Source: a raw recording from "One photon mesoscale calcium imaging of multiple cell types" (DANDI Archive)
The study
One-photon widefield imaging of the dorsal cortex of mice expressing GCaMP6 in one neuron class: excitatory, or PV, SOM or VIP inhibitory interneurons. Mice with labelled excitatory neurons were imaged awake and anaesthetized, the interneuron lines awake. The collection was made to compare cortex-wide activity across brain states and cell types.

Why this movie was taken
It is one of the anaesthetized recordings, mouse SLC06, GCaMP6 in excitatory neurons; the anaesthetic is not stated. No stimulus or behaviour is recorded. Both hemispheres are seen from above, front at the top. Left: fluorescence at 470 nm excitation, vessels dark. Right: 470 nm dF/F minus 395 nm (reference) dF/F, each against the pixel's median in this clip, from -2.7% (black) to +5.3% (white); brighter means more calcium. The signal is pooled; single cells are not resolved. Vessel-shaped changes and flicker outside the brain are residual blood or movement signals. The excerpt covers 0 to 59.7 s in 200 frames, each averaging three 10 Hz frames (0.3 s). Images were shrunk and smoothed, without motion or bleaching correction; the view may be mirrored. Scale not reliably recorded. The clip was not chosen for its content and may be uneventful.

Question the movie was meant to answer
How, if at all, does pooled excitatory-neuron calcium vary over time and across the two hemispheres under anaesthesia?

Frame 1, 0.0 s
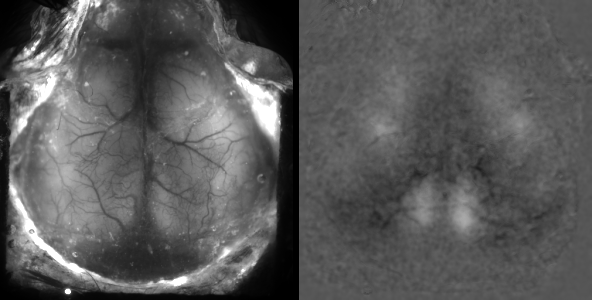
The dorsal cortex of both hemispheres lies under the camera, split by the dark midline sinus and crossed by surface vessels whose haemoglobin absorbs light. Excitatory neurons, mostly pyramidal cells, carry GCaMP6. When they fire, calcium enters and the indicator brightens, so each pixel pools the cell bodies, dendrites and axons of many neurons, weighted toward the upper layers. Callosal axons link matching areas of the two hemispheres, and thalamic inputs also help coordinate them. In other work, many anaesthetics push this network into slow alternation between depolarised, firing "up" states and silent "down" states, which can travel as waves. The recording asks whether such spontaneous fluctuations occur here, and how closely the hemispheres share them.

At the start the cortex is already unevenly active. Paired patches beside the posterior midline, probably retrosplenial cortex, sit above their clip median, slightly more strongly on one side. Weaker paired patches lie farther forward and lateral, probably in sensorimotor cortex. Medial frontal cortex and the posterolateral, probably visual, areas lie below their medians. This near mirror symmetry suggests coordinated bilateral activity rather than independent hemispheres. The fine dark lines follow vessels, so they are probably residual blood signal. One frame cannot show whether the patches are rising, fading or travelling.

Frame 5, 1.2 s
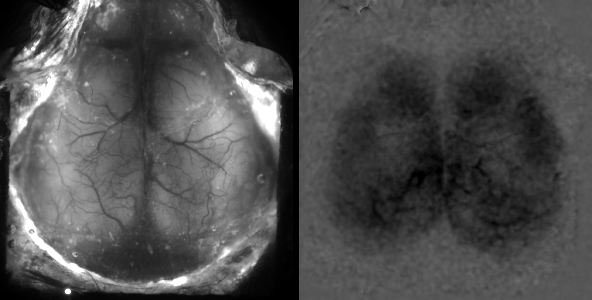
Excitatory neurons across both hemispheres have moved from patchy activity into a shared low-calcium state, probably a widespread "down" state in which many pyramidal cells cut their firing together. The retrosplenial patches faded almost completely within 0.3 s. Paired central patches, probably in somatosensory and parietal cortex, then jumped to well over 1% above median at 0.6 s and shrank by 0.9 s as frontal cortex began to fall. Skin outside the brain moved from 0.3 to 0.9 s, so these patches may reflect a twitch and its sensory feedback. By 1.2 s nearly the whole dorsal cortex lies below its median.

This order could reflect a travelling wave, or separate areas activating in turn; 0.3 s sampling cannot decide. The steepest fall, after 0.9 s, is plausible for GCaMP6 decay once firing drops. Tissue beyond the cortical edge stays unchanged, which argues against a lighting change, although the midline sinus darkens almost as much as the cortex and vessel lines remain, so scattered light and residual blood contribute. The near-simultaneous bilateral fall fits callosal or shared thalamic coordination, without distinguishing them.

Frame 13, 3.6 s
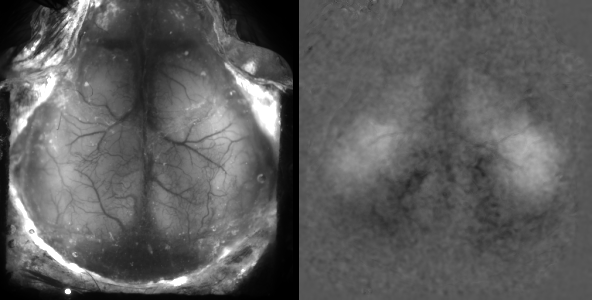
Excitatory neurons keep switching between shared low-calcium states and brief, regionally patterned activity, so the 1.2 s low was one phase of a recurring fluctuation. Retrosplenial cortex recovers first, in a weak paired rise at 1.5 s. By 1.8 s the pattern has reversed: paired frontal and anterolateral cortex rises while central, retrosplenial and posterior cortex drops over 2% below median, and by 2.1 s that deficit deepens as the anterior activity fades. Most of it is gone by 2.4 s, a jump that suggests widespread renewed firing, before a milder dip at 2.7 s.

At 3.0 s lateral, probably somatosensory (barrel), cortex activates first in one hemisphere, while its partner is still below median. By 3.3 s both are strongly active, and the later one is brighter and more compact. At 3.6 s activity extends anteromedially, probably toward motor cortex, which could be a wave carried by corticocortical axons or staggered local activation. The hemispheres therefore match in place but not always to within a sample in timing, and the side that starts first need not respond more strongly.

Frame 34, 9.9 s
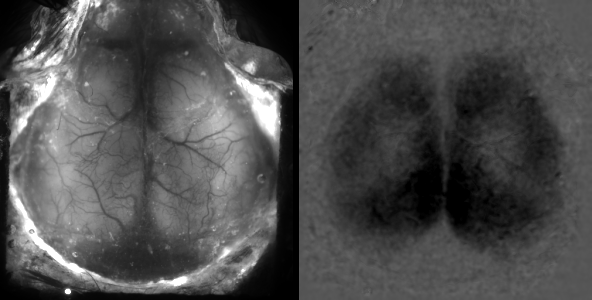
Excitatory neurons pass through several seconds of fast, regional switching, then drop into a deep low shared by both hemispheres, probably another widespread "down" state. The 3.6 s activity collapses into a mild broad low by 4.5 s, leaving only posteromedial cortex near or above median. Lateral and frontal cortex re-ignite at 4.8 s, and at 5.1 s retrosplenial and posterior calcium falls about 2.5% below median while the lateral foci stay active; by 5.4 s it is back above median. Retrosplenial neurons can thus fall silent and resume, apparently as a bilateral unit, while neighbouring networks keep firing. Paired retrosplenial activity recurs at 5.7 and 6.3 s, and strong lateral and frontal foci at 7.2 s are followed by another retrosplenial low at 7.5 s. Weaker anterolateral activity continues to 8.7 s.

At 9.6 s retrosplenial cortex is already about 0.9% low while central sensorimotor cortex is at median. By 9.9 s almost the entire cortex is low, deepest retrosplenially. Retrosplenial neurons therefore began to fall first. Central cortex may have been held up by the brief skin movement at 9.0 to 9.3 s; that movement has ended by 9.9 s, so it explains the low poorly.

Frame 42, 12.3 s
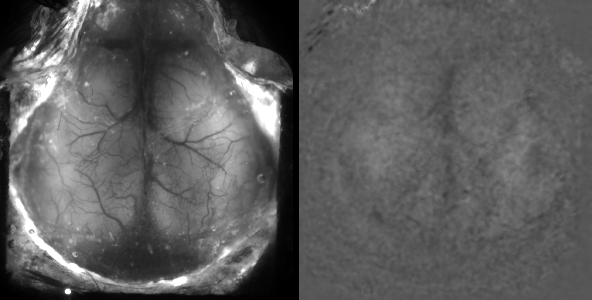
Excitatory neurons climb part of the way out of the shared low, region by region, then fall together into a second low at least as deep. At 10.2 s retrosplenial calcium has begun to recover while central sensorimotor cortex sinks further, so its relative sparing at 9.9 s was partly a delay. Small paired lateral foci, probably somatosensory, rise to about their medians at 10.2 s and fade by 10.8 s. Retrosplenial cortex alone rises above median at 10.5 s, but frontal, lateral and central areas stay low, and most of the cortex is still depressed at 11.1 s.

Retrosplenial calcium then drops again at 11.4 s, and by 11.7 s both hemispheres lie about 1.7% below median on average, with retrosplenial cortex deepest. The partial recovery therefore failed to recruit the network, as expected if local "up" states were too weak or too staggered to sustain one another. The exit is quite different: most of the deficit is gone by 12.0 s, and by 12.3 s nearly all cortex sits slightly above median, strongest laterally. This fits a near-synchronous return of firing in both hemispheres, though 0.3 s sampling cannot show which area leads.

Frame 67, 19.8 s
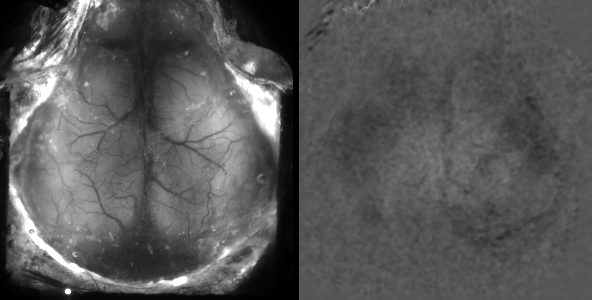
Excitatory neurons in anterolateral and posteromedial cortex now vary almost independently, so low-calcium states can be regional rather than cortex-wide. Strong paired lateral activity with a retrosplenial rise at 13.2 s gives way within 0.3 s to deep frontal and anterolateral lows, while posteromedial cortex is only mildly depressed. Calcium is near median by 14.7 s. At 15.0 and again at 17.7 s the reverse appears: anterolateral bands are active while retrosplenial and posterior cortex falls, by about 2% at 17.7 s. By 18.0 s the frontal areas are low and posterior cortex is back near median.

Frontal and lateral activity returns at 18.6 s, stronger in one hemisphere, before frontal cortex drops deeply at 19.2 to 19.5 s, when posteromedial cortex is raised. Opposition is thus common but not a rule: both regions are mildly low at 17.4 s, and their activity is essentially uncorrelated over this interval. Two loosely coupled networks fit this better than strict alternation, though travelling waves could contribute.

A compact sensorimotor focus at 15.3 s and a posterolateral focus at 16.2 s, in opposite hemispheres, lack equal partners, so local activation can escape bilateral coupling.

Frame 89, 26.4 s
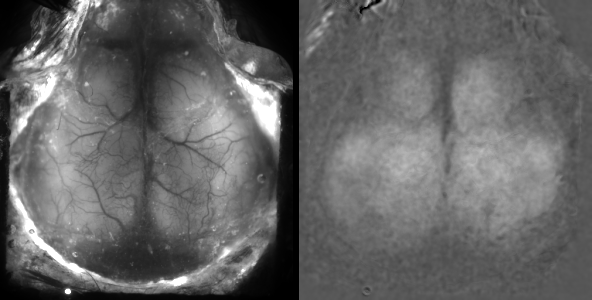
Excitatory neurons across both hemispheres now share a broad high-calcium state, the most extensive activation so far and probably a near-synchronous "up" state. It follows continued switching. Lateral and anterolateral cortex activates bilaterally at 20.7 s, more strongly in one hemisphere, and outlasts its partner there at 21.0 s; paired frontal and lateral areas are deeply low at 21.9 s. Central sensorimotor and parietal cortex rises from 23.1 to 24.0 s as movement appears outside the brain, then frontal, lateral and retrosplenial cortex fall together at 24.3 s with the central areas relatively spared.

At 24.9 s lateral cortex of the opposite hemisphere reaches about 2% with no partner. Medial and posterior cortex is mildly raised at 25.5 s, frontal and anterolateral cortex at 25.8 to 26.1 s, and by 26.4 s nearly all areas are high. The anterior activity may have recruited the rest, or thalamic or arousal drive engaged it in parallel.

Movement returns at 26.4 s, and central cortex is again strongest. In the bouts so far, near 0.6, 9.3 and 23.7 s, central calcium also rose relative to other areas, which suggests limb or trunk motor activity and its feedback. The brain image itself hardly shifts, so simple displacement is an unlikely cause.

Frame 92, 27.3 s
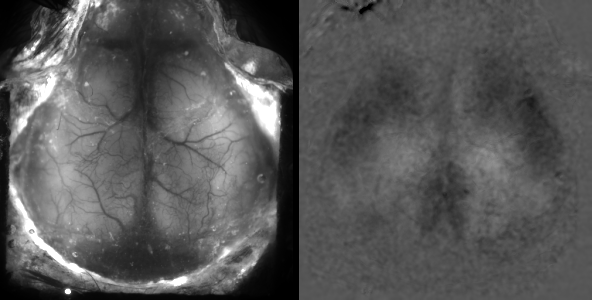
Excitatory neurons end the broad high state in regional steps, with central sensorimotor and adjoining parietal cortex the last to let go. By 26.7 s calcium has dropped in frontal, lateral and retrosplenial cortex, while the paired central patches keep most of their level, about 2% above median, through 27.0 s. The broad activation therefore did not simply decay everywhere at the same rate; the central neurons probably kept firing.

Activity reaches farther posterolaterally in one hemisphere at 27.0 s. Between 27.0 and 27.3 s frontal, anterolateral and retrosplenial areas fall sharply below their medians, probably entering a "down" state, while central calcium weakens but stays raised. Movement continues outside the brain from 26.4 to 27.3 s, and the central sparing at 9.9 and 24.3 s also came just after movement. A recurring limb or trunk motor signal and its sensory feedback could therefore hold these areas active after their neighbours stop; local recurrent excitation or continuing thalamic drive remain possible. Few bouts have occurred, so the link is suggestive. The smooth, mirrored regional split makes image displacement an unlikely explanation.

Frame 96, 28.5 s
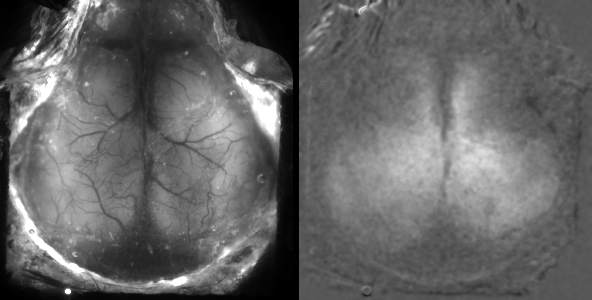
Excitatory neurons complete one low and enter another widespread high-calcium state, with activity appearing first anterolaterally and then behind and medially. The spared central cortex joins the low by 27.6 s, when both hemispheres are depressed and retrosplenial cortex deepest, so its sparing at 27.3 s was a brief delay, as at 9.9 s. By 27.9 s paired frontal and anterolateral bands, probably motor and somatosensory, are above median, with a compact focus stronger on one side, while posterior cortex remains low.

Posterior calcium nears median by 28.2 s as the anterior bands weaken. By 28.5 s central, parietal and posterolateral cortex and strips beside the frontal midline are high in both hemispheres, while anterolateral cortex has settled near median. The order fits a front-to-back wave through corticocortical axons, or staggered thalamic drive.

Strong movement signals at the skull edges accompany this high, as at 26.4 s, so motion may inflate it; the earlier anterior rise came with little movement.

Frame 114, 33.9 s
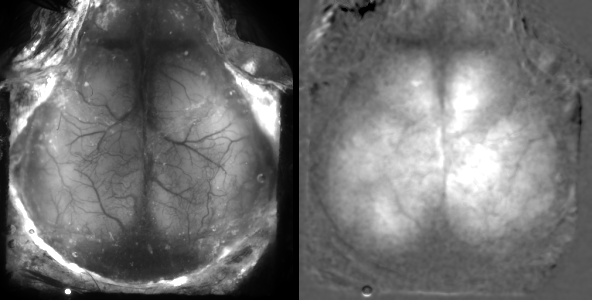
Excitatory neurons across both hemispheres have left the deep high-low switching for a raised-calcium state that lasts throughout this interval. Paired central sensorimotor and parietal areas surge to about 5% above median at 28.8 s and again at 29.4 s; activity then spreads more evenly and reaches posterior, probably visual, cortex by 30.3 s. By 33.9 s it surges again, strongest in medial frontal and parietal cortex of one hemisphere, with a compact posterior focus in the other. The hemispheres share the overall state but not every local peak. Calcium still fluctuates within a second, but no sample falls near a shared low. In other work arousal replaces up-down switching with a persistent "up" state (PMC8417369); that, or lightening anaesthesia, probably applies here, with movement throughout and strongest near 32.7 s.

Blood changes flatter the plateau. In central cortex the uncorrected fluorescence also surges, by nearly 7%, but then fades to about 2%, while the implied reference signal falls from above to below its median, as expected if activity draws in more blood. Frontal cortex stays raised without correction. The sinus, which holds no neurons, lights up at 32.7 and 33.6 to 33.9 s, so movement or blood also inflates that last surge.

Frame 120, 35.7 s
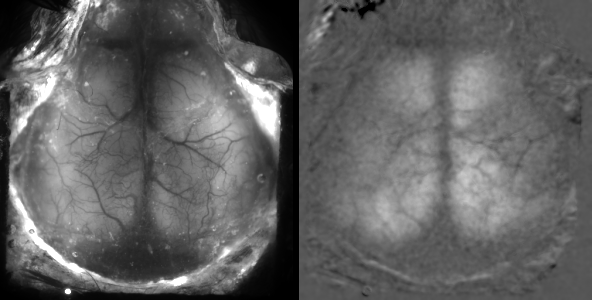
Excitatory neurons across both hemispheres stay in the raised-calcium state while the surge on top of it collapses. Most of that surge is gone by 34.2 s, together with the bright streak along the midline sinus, so part of it was movement or blood. Calcium eases further by 34.5 s, and a smaller bilateral rise follows at 34.8 s. At 35.4 s parietal cortex of one hemisphere brightens locally, without an equal partner. None of these consecutive 0.3 s samples contains a deep, shared low, which fits persistent firing better than full up-down switching.

By 35.7 s lateral, probably somatosensory, cortex has sunk close to its median, while paired medial frontal and posterior, probably retrosplenial and visual, areas remain above theirs. Frontal and retrosplenial cortex is also above median without the reference correction. Central sensorimotor cortex is not: its uncorrected fluorescence has dropped about 1% below median, and its apparent elevation depends on a reference signal depressed by about 3%, probably by increased blood. Firing there may already have faded, so the raised state is narrowing to frontal and posteromedial cortex as arousal or regional drive wanes.

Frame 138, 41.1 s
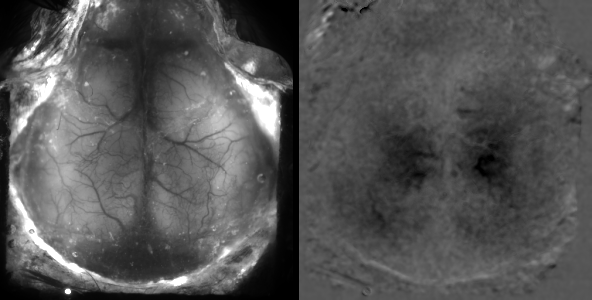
Excitatory neurons are leaving the high-calcium state region by region, and this time central cortex leads. From 36.0 s paired central sensorimotor and adjoining parietal areas dip below their medians, while medial frontal and retrosplenial cortex stay raised. The corrected deficit is unsteady at first, with brief recoveries such as 37.2 s, then deepens to about 2% by 41.1 s, when posterolateral cortex drops too.

Fast regional switching is already back. At 37.8 s retrosplenial calcium falls from clearly raised to about 1% below median in both hemispheres and rebounds within 0.3 s. Lateral, probably somatosensory, foci light up at 38.7 s, stronger on one side, and as a balanced pair at 40.5 s.

Central cortex was the last to join the lows at 9.9 and 27.3 s, so that order is not fixed. Blood is unlikely to create its depression: uncorrected central fluorescence falls further, to almost 4% below median at 41.1 s, and the implied reference is low, as if blood absorption were raised. Subtracting a low reference lifts the corrected signal and so hides part of the fall. Reduced firing after the movement period, through weaker thalamic drive or adaptation, fits better, although vessel outlines show the correction is imperfect.

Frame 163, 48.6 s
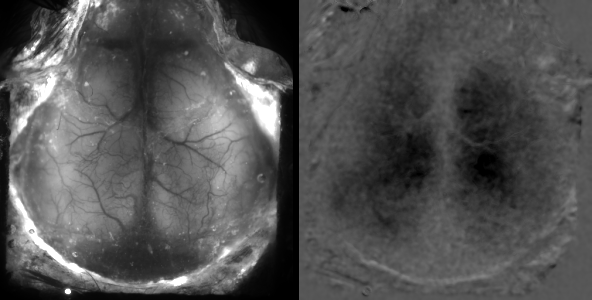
Excitatory neurons switch in brief, paired regional episodes around a lasting central depression, as the network settles after the movement period. Retrosplenial neurons activate bilaterally at 42.3 s, more than 1% above median, and are below it by 43.5 s. Paired lateral areas, probably somatosensory, activate again and again, at 42.9, 44.1, 46.2 and 48.3 s. The last two bouts are followed within 0.3 to 0.6 s by a broad low that takes in frontal, probably motor, cortex, at 46.8 and 48.6 s. A spent lateral "up" state may therefore end in a wider pause, perhaps through adaptation or recruited inhibition. Retrosplenial cortex is relatively spared at 48.6 s, unlike at 9.9 s, so the depth of these lows is not tied to one area.

Central sensorimotor and parietal calcium stays below median in every sample, easing at 42.3, 46.2 and 47.1 s and deepening between. Uncorrected central fluorescence sinks to about 4.6% below median at 44.1 s while the reference is low too, so subtraction lessens this depression and blood cannot explain its direction. Fast changes in firing thus appear to ride on a slower fall in central activity.

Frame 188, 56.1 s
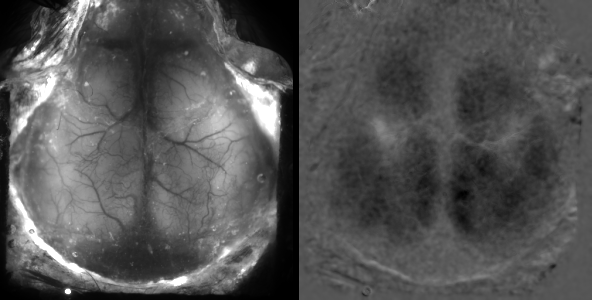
Excitatory neurons keep switching in brief regional episodes, and each burst of paired lateral, probably somatosensory, activity is now followed by a wider low. Lateral foci at 51.0 s give way at 51.3 s to a deep frontal, central and retrosplenial low; foci at 53.4 s lead by 54.0 s to a low across almost the entire cortex, the deepest since 11.7 s; foci at 54.9 s are followed by a frontal low at 55.2 s. A spent "up" state may end in a shared pause through adaptation or recruited inhibition. Retrosplenial cortex joins the first two lows but is raised at 55.2 s, then low from 55.5 to 56.1 s, so it keeps partly separate timing.

At 56.1 s most cortex is low except for a small sensorimotor focus in one hemisphere with a fainter partner.

Lateral strength changes sides: the same area is slightly active in one hemisphere and low in the other at 54.3 s, yet by 54.9 s the second hemisphere is stronger. Fixed differences in indicator expression cannot explain that; local excitability probably contributes.

Uncorrected central fluorescence returns above median from about 53 s while corrected values stay low. Central firing is probably recovering, with changing blood now exaggerating the remaining deficit.

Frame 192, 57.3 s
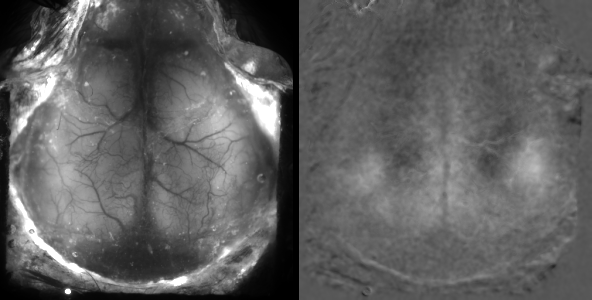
Excitatory neurons complete the shared low and then leave it, with retrosplenial cortex rebounding first. The small sensorimotor focus is gone by 56.4 s without recruiting its neighbours, so it looks more like a brief local event or a remnant than the start of a widespread "up" state. Retrosplenial calcium is still about 2% low then, yet by 56.7 s it is more than 1% above median in both hemispheres. So abrupt a rise suggests many neurons resumed firing together, perhaps through local recurrent excitation or shared thalamic drive. The midline sinus stays darker between the active areas, arguing against a purely movement or blood effect.

Lateral cortex follows at 57.0 s. By 57.3 s it has concentrated into paired foci, probably somatosensory and stronger on one side, while retrosplenial activity holds its strength and spreads into adjoining posterior cortex. Central sensorimotor and parietal patches between these areas lag below median until 57.3 s, when they only reach it. Activity is therefore not seen crossing that cortex as a continuous wave; separate recruitment or long-range connections fit better, though 0.3 s sampling could miss a fast, weak front.

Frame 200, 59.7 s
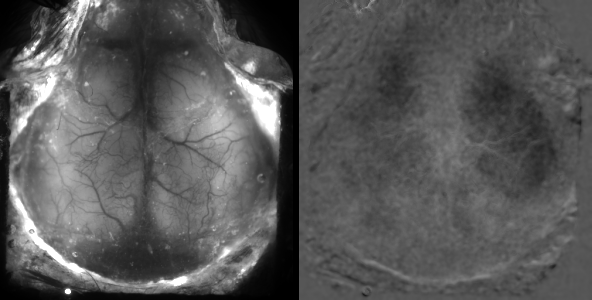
Excitatory neurons end the clip still switching quickly between regional active and quiet states, with anterolateral and posterior cortex only loosely coupled. The paired lateral foci are gone by 57.6 s, when retrosplenial and posterolateral calcium is low. By 58.2 s a posterior band, probably retrosplenial and visual, is raised while lateral cortex is depressed; at 58.5 s the posterior areas fall too, so the two regions do not simply alternate.

A posterolateral focus without an equal partner appears at 58.5 s, bordering the low. Most of that low has lifted by 58.8 s, when weaker activity sits farther forward; this could be local spread or separate recruitment. Mild, broad activation at 59.4 s, with one small sensorimotor focus, gives way within 0.3 s to frontal and lateral lows, probably a regional "down" state.

The lows at 58.2, 58.5 and 59.7 s are deeper in one hemisphere, so shared callosal or thalamic drive probably aligns timing better than strength. Persistent vessel outlines indicate residual blood signal, but these rapid regional reversals look mainly neuronal.

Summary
Excitatory neurons excite one another through local and long-range axons, while callosal and thalamic connections help align the hemispheres. Known anaesthetic "up" and "down" states probably explain much of the switching here, though pooled calcium cannot confirm them. Until about 28 s, brief regional activity alternated with cortex-wide lows (1.2, 9.9, 27.6 s; deepest at 11.7 s) and regional lows (5.1, 13.5, 17.7 s). Central sensorimotor cortex tended to rise when the animal moved (0.6, 23.7, 26.4 s).

From 28.5 s calcium surged with movement and stayed raised to about 35 s with no shared low, probably because arousal or lightening anaesthesia depolarised the network; blood changes then kept the corrected central signal high after the uncorrected one had faded. Central cortex sank below median from 36 s and recovered slowly. Brief regional switching was back by 37.8 s; from 46 s, lateral bursts were repeatedly followed by wider lows, the deepest at 54.0 s.

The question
The movie largely answers this. Pooled excitatory calcium varies strongly, often reversing within 0.3 s, on top of changes lasting many seconds. Matching areas in the two hemispheres vary together (correlation about 0.84 to 0.98 before 28 s), as in rats under isoflurane, where bursts start in shifting local spots yet matching areas stay correlated (PMC7835516). The match is looser in lateral cortex: one side led by up to a sample at 3.0 s, and foci at 15.3, 24.9, 35.4 and 58.5 s had no equal partner. Still unclear are lags below 0.3 s, wave direction and the exact blood contribution. Nor does one clip show that anaesthesia causes the pattern: an awake clip of the same mouse has smaller, but still bilateral, fluctuations.

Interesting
1. Retrosplenial cortex keeps partly separate timing. It drops or rebounds within 0.3 s in both hemispheres (5.1, 10.5, 37.8, 56.7 s) while other areas do otherwise, and follows anterolateral cortex only weakly. Its neurons may have their own recurrent or thalamic drive. Confidence is moderate. Test: faster imaging, then local silencing.

2. Central cortex rises with movement, then stays depressed for over ten seconds after the surge. The uncorrected signal falls even more, and the low reference means blood would mask this fall until about 48 s, so reduced firing is likely; later, correction probably exaggerates the deficit. Confidence is moderate. Test: electrical recording and limb tracking over repeated arousals.

3. Lateral cortex changes its stronger side between 54.3 and 54.9 s, and the side that starts first at 3.0 s is not the stronger at 3.3 s. Common input may set roughly when areas activate, while local excitability sets how strongly. Confidence is moderate that the asymmetry is real, low about its mechanism. Test: compare paired amplitudes and lags before and after callosal silencing.

